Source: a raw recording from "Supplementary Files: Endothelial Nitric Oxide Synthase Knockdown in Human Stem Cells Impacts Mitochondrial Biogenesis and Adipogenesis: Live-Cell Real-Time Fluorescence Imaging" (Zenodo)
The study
The authors use an inducible lentiviral vector to knock down endothelial nitric oxide synthase (eNOS, NOS3) in human adipose-derived mesenchymal stem cells (hMSCs). They study mitochondria and fat-cell differentiation by live imaging in adipogenic medium (insulin, IBMX, dexamethasone).

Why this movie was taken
It is the co-culture condition, in which knockdown cells are grown with control hMSCs pre-stained with MitoTracker and Hoechst; the dataset also includes cultures given mitochondria purified from control cells. Green: TurboGFP reporter of the knockdown vector. Red: MitoTracker Red CMXRos, mitochondria. Blue: Hoechst 33342, DNA. Red over green looks yellow; blue over green looks cyan. There is no lipid stain. Cells are on glass at 37 C, 5% CO2, on an inverted microscope. Single merged-colour panel, 382 frames. The authors label it days 8 to 24 of culture, but this is unverified: no time stamps, frame interval or scale are recorded. Whether the same field is followed throughout is not stated. The 8-bit merged video was shrunk to 840x640 with a fixed gamma of 0.8; the brightest green is saturated. Dye dilution or bleaching cannot be excluded.

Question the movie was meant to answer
How do GFP-marked knockdown cells and control cells behave together over time in adipogenic medium, and where are the mitochondrial and DNA dyes found?

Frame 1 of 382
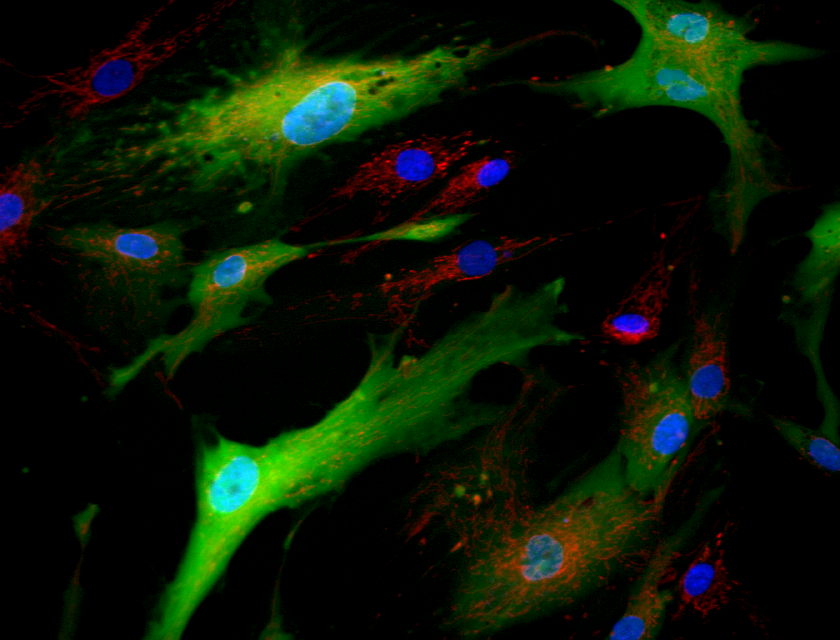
This culture mixes human fat-derived stem cells carrying the eNOS knockdown vector, marked by TurboGFP, with control cells that lack it. In other work, eNOS-derived nitric oxide restrains respiration at cytochrome c oxidase and promotes mitochondrial biogenesis (PMC3546744). Insulin, IBMX and dexamethasone normally drive such cells through C/EBP factors to PPARγ, toward lipid-filled adipocytes with more mitochondria. The movie asks how the two populations behave side by side, and whether control cells' mitochondria or dyes appear in knockdown cells.

The cells still look mesenchymal: spread, spindle-shaped or branched, sparse enough to leave bare glass, with none packed with large round vacuoles. A few small GFP-excluding holes in the large upper knockdown cell could be vacuoles or early lipid droplets; without a lipid stain they stay ambiguous. TurboGFP varies widely between cells, probably reflecting vector copy number or induction, so faint cells are hard to assign.

GFP-negative cells hold MitoTracker in short rods and threads around the nucleus. GFP-positive cells already contain MitoTracker-labelled filaments at least as strong, and Hoechst-labelled nuclei, so both dyes are in both populations at the outset and neither dye alone marks a control cell. Direct staining, dye leakage or earlier organelle transfer could explain this. Leakage is plausible for both dyes: MitoTracker Red can move between cells without any mitochondria moving, including from fat-derived stem cells (PMC10917768). A thin GFP-positive process runs among control cells, but no transfer is visible.

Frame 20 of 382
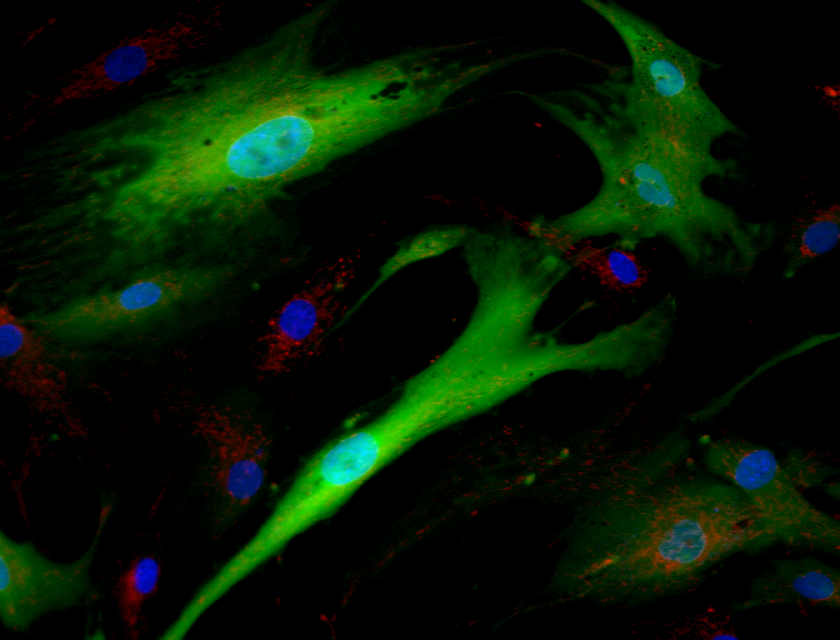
Both populations are still behaving as migrating mesenchymal cells rather than settling and filling with lipid. The bright central knockdown cell is polarised: its nucleus advances as the rear narrows to a tail, and its leading lamella splits into two lobes, one reaching a control cell. Actin-driven protrusion at the front and rear contraction probably power this. Several control cells travel faster; one squeezes past its neighbour and crosses the culture, showing that contact can be brief.

The thin GFP-positive process noted earlier separates as its cell body moves away, leaving a nucleus-free fragment with MitoTracker-labelled contents beside control cells. Such debris could carry mitochondria between cells, but no uptake is visible.

MitoTracker fades smoothly across the whole field, to about 55% of its starting level by this frame, in knockdown and control cells alike, while TurboGFP stays level. Hoechst fades too, more slowly, in the same tracked cells. A shared decline of two unrelated dyes points to bleaching or dye loss more than to a knockdown effect or depolarisation. The mitochondria also look shorter and more granular, so true fragmentation, perhaps from phototoxicity, may be added to it. In the large upper knockdown cell, the holes become fewer, larger and irregular, perhaps merging vacuoles.

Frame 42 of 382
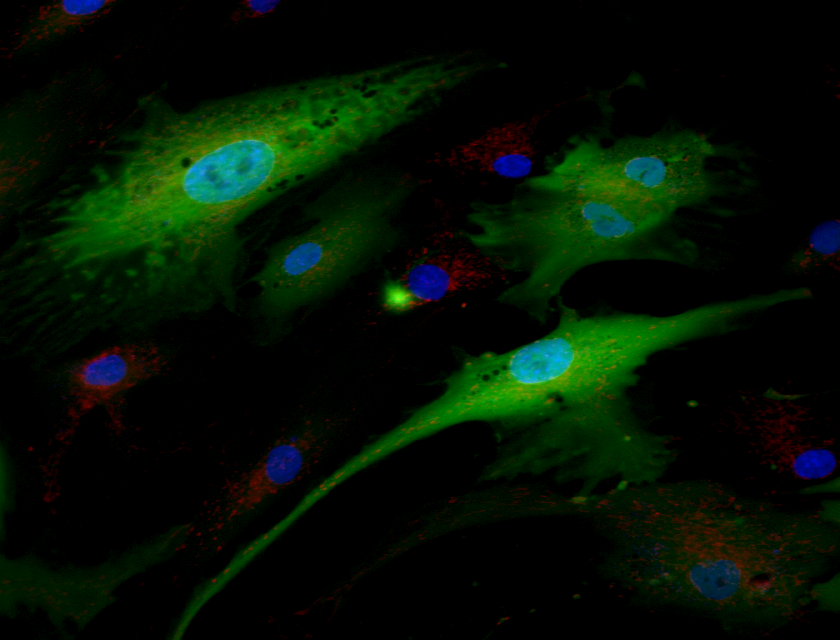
A control cell has run into the nucleus-free knockdown fragment, which then collapses from a spindle to a compact, bright TurboGFP ball beside that cell's nucleus. The collapse is quick after a slow shortening, so the fragment probably lost adhesion; rounding alone could brighten it. The ball stays with the control cell, either stuck on top or engulfed. Phagocytosis could deliver knockdown mitochondria to a control cell, but no TurboGFP spreads through its cytoplasm, so transfer is unproven.

The central knockdown cell resolves its forked front: the lobe touching the paired-nucleus cell thins and lets go, and the nucleus advances toward the surviving branch, probably as actomyosin tension favours it. A fresh ruffled lamella also spreads beneath the nucleus, so the cell again has two fronts. The paired-nucleus knockdown cell (or two touching cells) retracts its tail and becomes more compact.

Small round GFP-excluding holes now persist behind the central cell's nucleus and multiply in the large upper cell, reversing the decrease noted earlier. Vacuoles or early lipid droplets both fit.

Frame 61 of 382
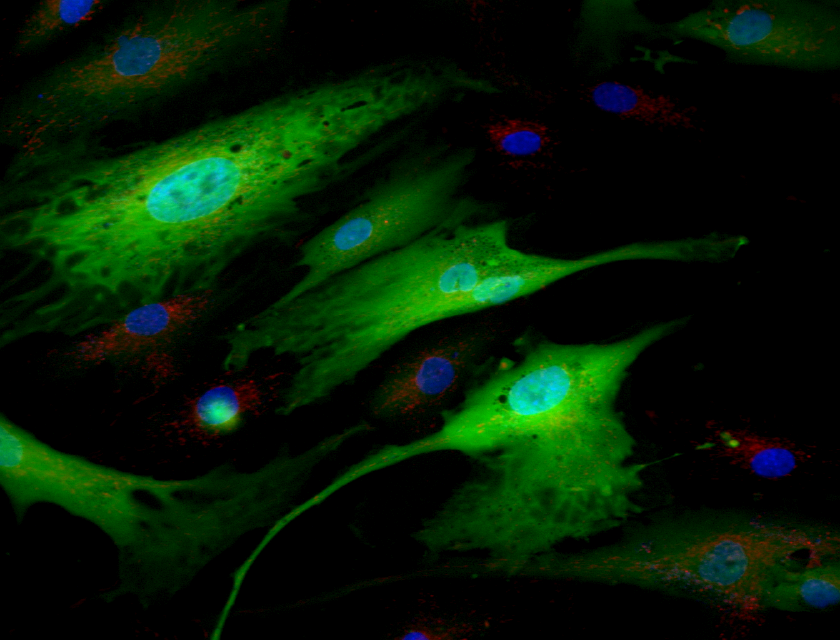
The paired-nucleus knockdown cell has repolarised. It extends a broad, ruffled lamella between its two knockdown neighbours and leaves a long, thin tail behind. Its nuclei move together and become adjacent within what looks like one cytoplasm, favouring a binucleate cell over two touching cells. Its TurboGFP brightens as it narrows, probably partly because it thickens, although other knockdown cells brighten too. A thin bridge to the central knockdown cell stretches and disappears, so that contact was temporary.

The central cell shortens its upper process and widens its lower lamella, so the newer front is winning. A fine strand now points from it toward TurboGFP-positive fragments beside a control cell, but no transfer is visible.

The TurboGFP ball travels with its control cell, shifting around and then over the nucleus. It could be surface-bound or engulfed, and its reporter remains confined.

In the large upper cell, many gaps become elongated and net-like toward the edge, fitting thinning or retracting cytoplasm better than lipid droplets.

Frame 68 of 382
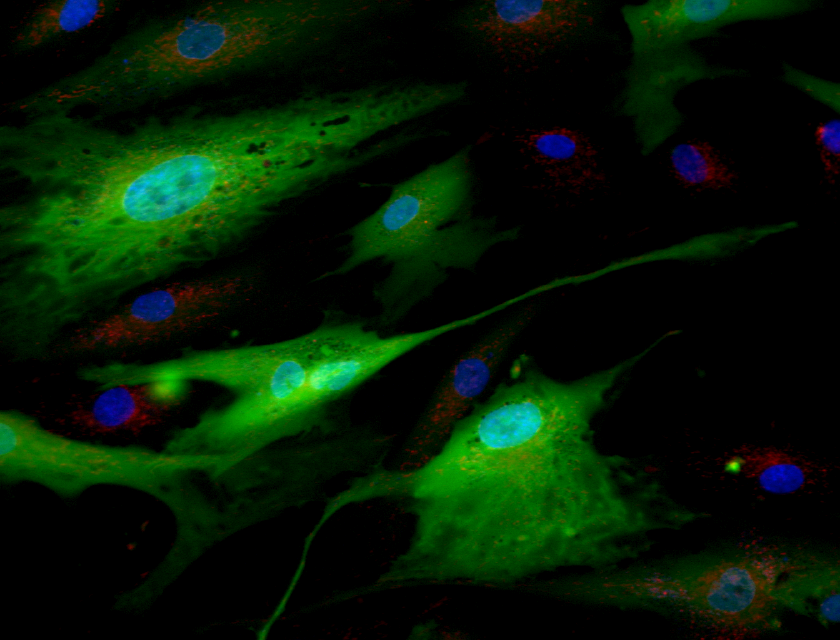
The binucleate knockdown cell is now migrating as one unit: both nuclei advance together, overlapping and then separating slightly, while its rear is drawn into a very long, thin tail. That fits strong forward traction with a rear adhesion that has not let go. Its broad front splits into two lobes, and one reaches the control cell carrying the TurboGFP ball.

The ball slides off that control cell's nucleus and ends up blurred, probably above the focal plane, between the control cell and the knockdown lobe. This favours a surface-attached remnant over an engulfed one, though neither uptake nor handover is visible.

As the binucleate cell leaves, its smaller knockdown neighbour spreads new lobes into the freed space, probably as contact restraint on protrusion is released.

The central knockdown cell favours its broad lower lamella for now, with its upper process thinning. The strand pointing from it disappears, and the fragments condense into one bright body beside the control cell, much as the earlier fragment did.

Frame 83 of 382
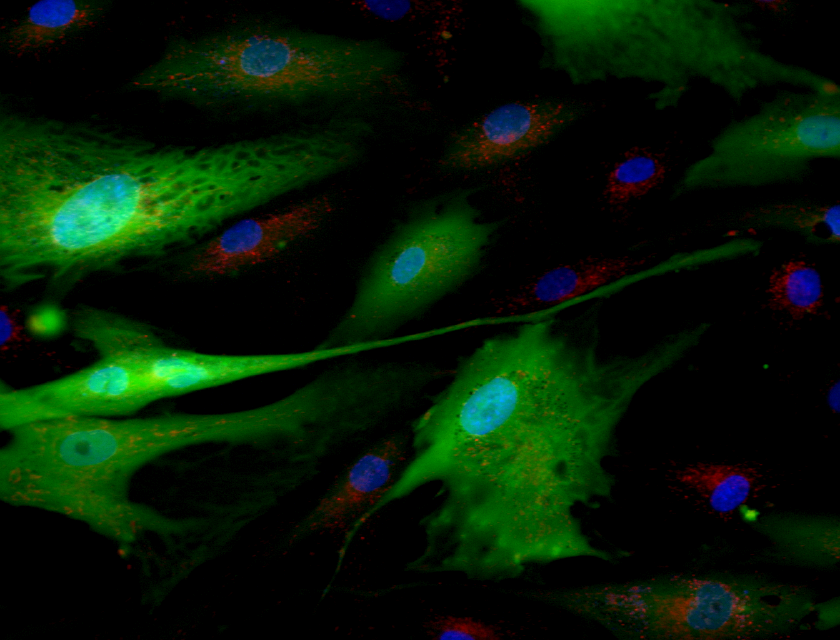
The binucleate knockdown cell resolves its forked front. Its upper lobe first broadens, then thins and fades, while both nuclei advance along the lower branch, probably because adhesion and actomyosin tension favour that branch. Its very long tail stays attached, so front and rear remain poorly coupled.

The TurboGFP ball touches the failing upper lobe but leaves with its control cell. It wobbles at that cell's edge, still out of focus, with MitoTracker-labelled contents. This supports tethering to the surface over handover, and no reporter spreads. The second bright body likewise moves around its control cell's nucleus to the opposite side.

The smaller knockdown neighbour contracts abruptly, brightening as it thickens, then respreads as a smooth spindle, so its earlier lobes were exploratory. A control cell migrates to the long tail and elongates along it, perhaps guided by contact.

The central cell switches fronts again: it pushes a broad upper process up to that tail, then partly withdraws it. The large upper cell's gaps become a regular elongated mesh, again favouring thinned cytoplasm over lipid.

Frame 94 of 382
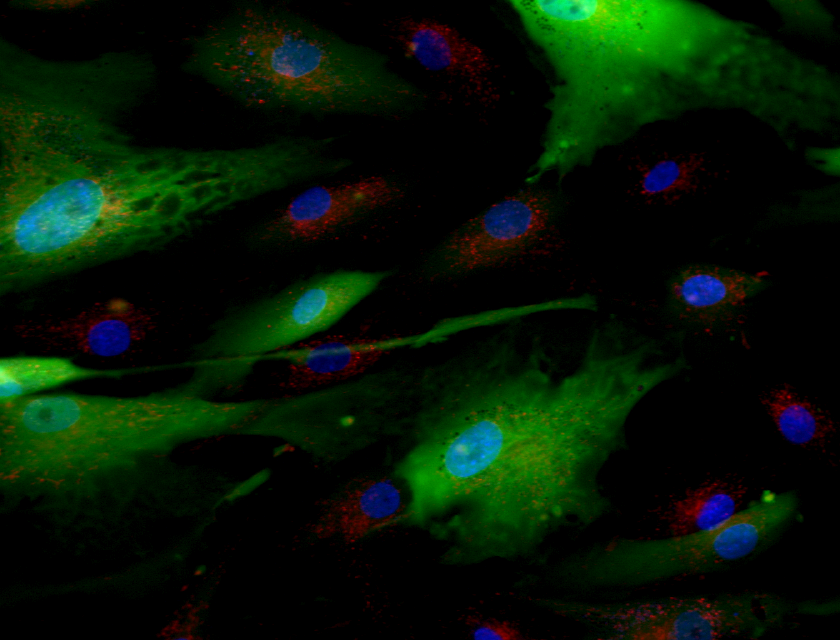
The TurboGFP ball abruptly loses its reporter while beside its control cell. It blurs and seems to swell; then, between one frame and the next, its TurboGFP drops by nearly two thirds while its MitoTracker stays level, leaving a small MitoTracker-labelled remnant next to the nucleus. Membrane rupture would release soluble TurboGFP but retain CMXRos, which binds protein thiols; defocus would have dimmed both. If the ball was engulfed, acid quenching or digestion is an alternative, so uptake is open again. The control cytoplasm gains no visible TurboGFP, and mitochondrial transfer remains unproven.

The binucleate knockdown cell keeps moving away, and its tail thins to a thread. The tail tip touches a control cell and then pulls back, its end thickening, so only the outermost rear adhesion has clearly let go. Another control cell stays along the thread.

The central cell withdraws its thin side process, while its lower-left knockdown neighbour extends a lobe toward it. In the large upper cell the mesh coarsens into fewer, larger oval gaps near the nucleus, making merging vacuoles plausible again alongside thinned cytoplasm.

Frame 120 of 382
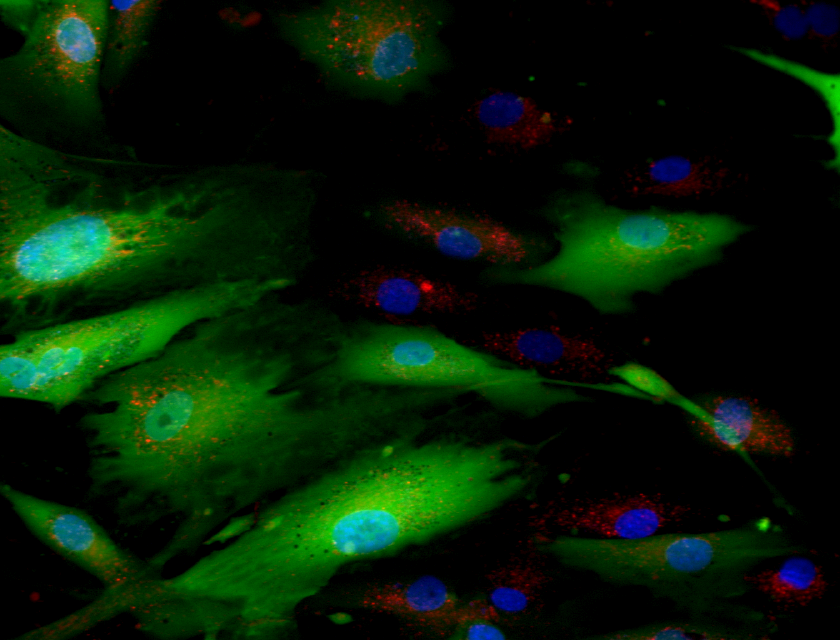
The binucleate knockdown cell has lost its trailing tail to the culture. The thinning thread disappears while the distal part thickens, shortens and survives as a nucleus-free piece with MitoTracker-labelled contents. Traction probably severed a tail whose adhesions held. A control-like cell moves against this piece, and one arm now crosses its nucleus; neither uptake nor transfer is visible.

The remnant of the TurboGFP ball stays with the same control cell. Its last TurboGFP fades over about a dozen frames while it sharpens into focus, and it then travels tucked against the nucleus as one bright MitoTracker-positive body. Coming down into the plane of the cell and moving with it fits engulfment, with acid quenching or digestion removing the reporter, better than a loose surface ball. The label stays in one compact body rather than joining the control cell's mitochondrial network, so this is not evidence of usable mitochondria being passed on.

The brightest knockdown cell draws its front into a tail and leaves, carrying clustered round holes that make good lipid-droplet candidates. The central cell repolarises into a diagonal spindle as similar, smaller holes multiply around its nucleus. A knockdown cell with clustered nuclei enters from the side where the binucleate cell left. The large upper-left cell loses its oval gaps, arguing against stable lipid there.

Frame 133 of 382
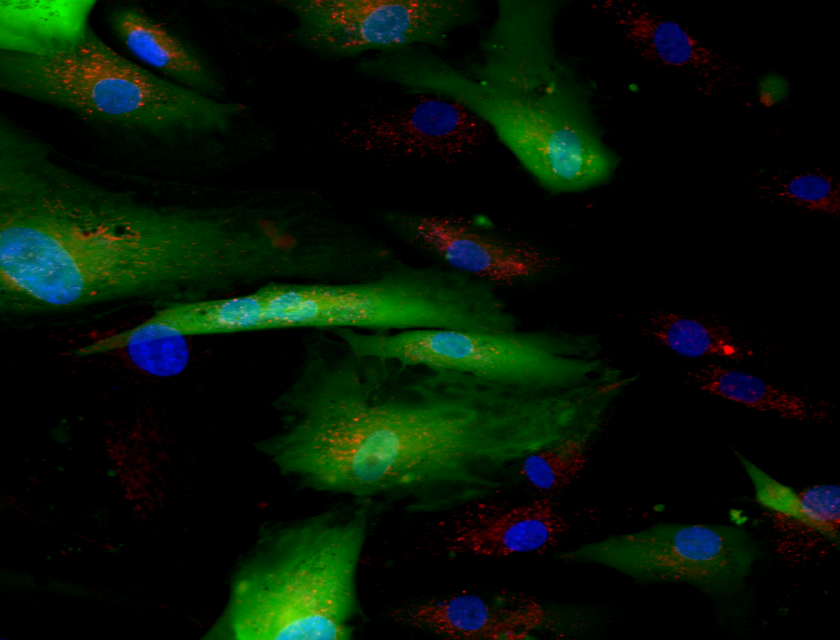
The left-hand knockdown cells have advanced together toward the control cells, while neighbours in between hardly move, so this is migration, not stage drift. The cell with clustered nuclei elongates and its nuclei spread out in line, as if squeezed by its narrowing body; a control cell with a large Hoechst-bright nucleus crosses its tail. The broad, thin cell below retracts its rear and follows; oval gaps open where its lamella meets the smaller knockdown cell, so these are spaces in or between lamellae, not lipid.

The central cell reverses polarity: its diagonal front becomes a tail as it leaves, still carrying small round holes, good but unproven droplet candidates. In the large upper-left cell the nucleus rotates by roughly a right angle, probably through dynein and microtubules, and irregular perinuclear gaps return.

The thread to the nucleus-free tail piece breaks. The piece shortens but stays with its control cell, without visible reporter spread. The first ball's MitoTracker remnant still rides beside its migrating control nucleus, fitting an internalised, undispersed body.

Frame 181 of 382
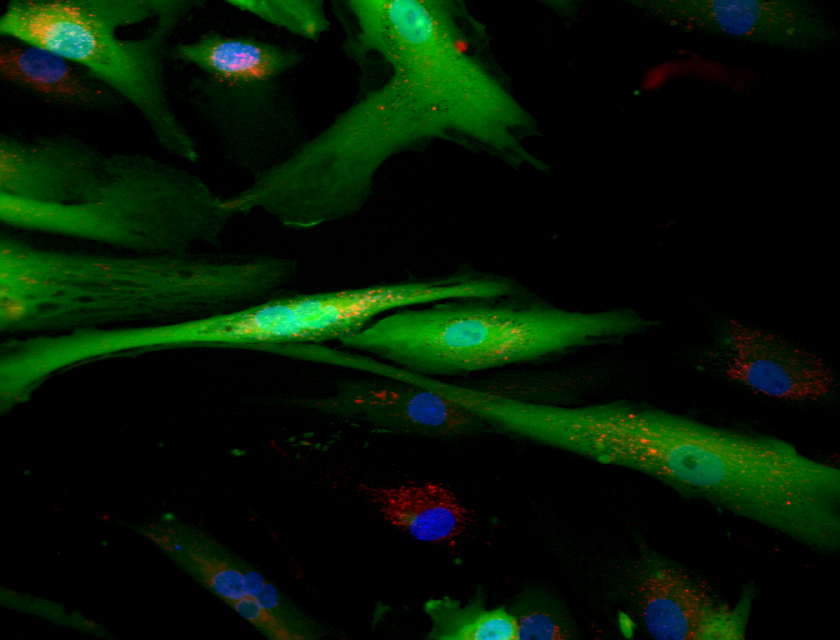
The broad, thin knockdown cell has become a fast, polarised migrant. It shrinks to a spindle and moves toward the control cells, its rear forking around a very weakly TurboGFP-positive cell. One tail stays as a long cable; the other thins to a thread, then breaks into beads, so knockdown cells again shed cytoplasm while migrating. Its MitoTracker changes from perinuclear rods to scattered round puncta, fitting fragmentation or lysosomal dye.

The upper knockdown cell briefly forms a TurboGFP-rich ring around a MitoTracker-containing, TurboGFP-poor core, resembling a phagocytic or macropinocytic cup. The ring then disappears, and ingestion cannot be confirmed.

The cell with clustered nuclei narrows its former front and lengthens its rear process, so polarity is shifting. Small round holes multiply around its nuclei and its neighbour's, strengthening the case for early droplets, though vacuoles also fit.

A weakly TurboGFP-positive cell with several unequal nuclei enters; failed cytokinesis, fusion or nuclear fragmentation could explain it.

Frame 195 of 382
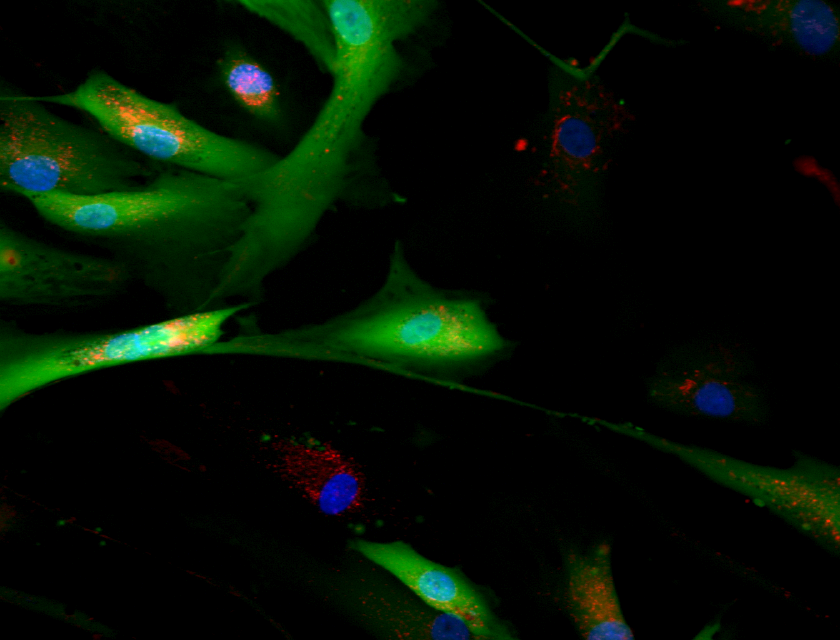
The cell with clustered nuclei has now reversed polarity: its narrowed former front became a tail and is withdrawing, quickest toward the end, while its nuclei travel back the other way. Small holes around its neighbour's nucleus become hard to see as that cell draws in its tip and extends a new side process; defocus could hide them, but this weakens the droplet case.

The upper knockdown cell resolves another forked front. Its upper branch withdraws while the lower one lengthens, then spreads over or against knockdown cells advancing from the left.

The very weakly TurboGFP-positive cell crosses the broad migrant's tail, which thins to a beaded thread, so contact barely impedes it. Another control-like cell enters, apparently pulling a knockdown process into a V at its rear, suggesting adhesion. A compact MitoTracker-positive body leaves the upper knockdown cell's edge and ends up beside this newcomer, but stays separate. A different control cell reaches TurboGFP-positive debris, without visible uptake.

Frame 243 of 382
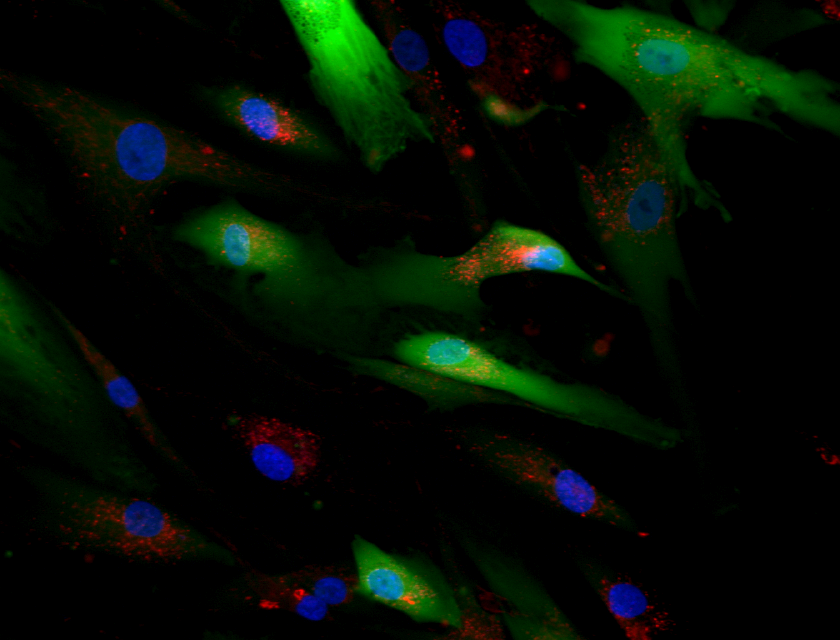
A control-like cell below divides. Flat, with a bright MitoTracker clump beside its nucleus, it rounds up off the glass within a single frame, its DNA splits into two masses about two frames later, and two cells lie apart one to two frames after that. They then reattach together, each with a small nucleus. The clump goes to one side instead of being shared. Division therefore happens in this adipogenic medium, and it spreads both dyes to new cells without any transfer.

The upper knockdown cell withdraws its long branch, and its two left-hand neighbours respond differently. One slips past the branch and migrates on as a spindle. The other spreads a thin, ruffled lamella into the freed space, probably as contact restraint lifts. A very bright knockdown cell, perhaps the same upper one, pushes in a fan-shaped front, with clustered small holes at the margin of its thick body, again droplet candidates.

The broad migrant's cable breaks and shortens into a nucleus-free spindle under the central cell. The V-shaped process stretches as the control-like cell pulls away, supporting adhesion, then is lost, probably collapsing into the compact TurboGFP- and MitoTracker-positive body beside another control cell. The released cell reverses direction, its separate MitoTracker body following; that body presses against a passing knockdown cell but leaves with the control cell, so no uptake is visible.

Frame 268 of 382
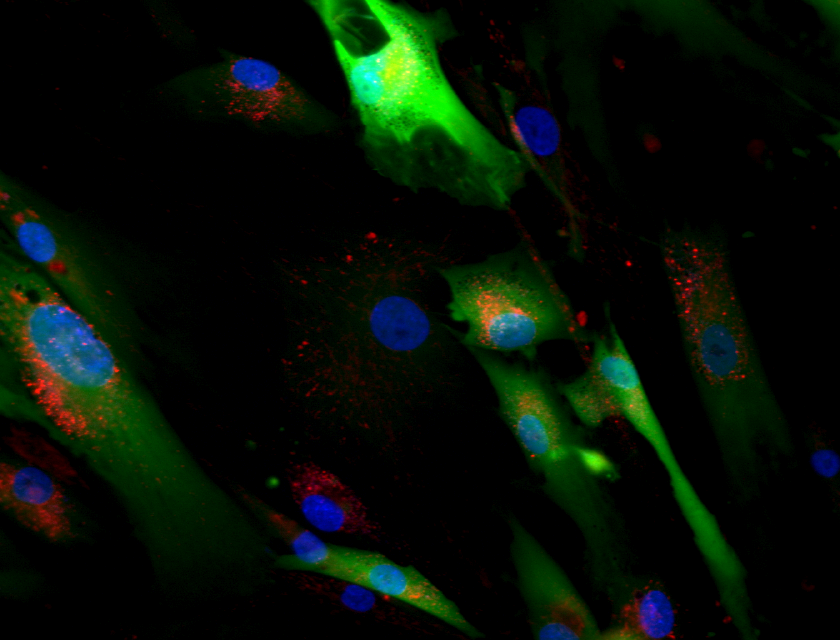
The two daughter cells below separate quickly and one leaves, with most of the bright MitoTracker clump on its side. Dye, and presumably the mitochondria carrying it, is thus inherited unequally without any intercellular transfer.

The brightest knockdown cell advances into view, its thick body edged by many small round holes that persist as it moves, the best lipid-droplet candidates so far. Its thinned front and the large rear gap look like stretched or missing cytoplasm instead: TurboGFP-positive strands cross the gap, which a smooth vacuole would not show.

A large-nucleus control cell crosses the culture, flattening as its nucleus rounds. It touches a knockdown cell, whose facing edge then pulls back, fitting contact inhibition of locomotion. That knockdown cell had already reversed direction, apparently shedding its former tip.

The nucleus-free spindle collapses abruptly into a TurboGFP ball, left behind by the central cell and now beside another knockdown cell; uptake is unproven. A knockdown cell with a very large nucleus enters, possibly polyploid, with dense MitoTracker around it.

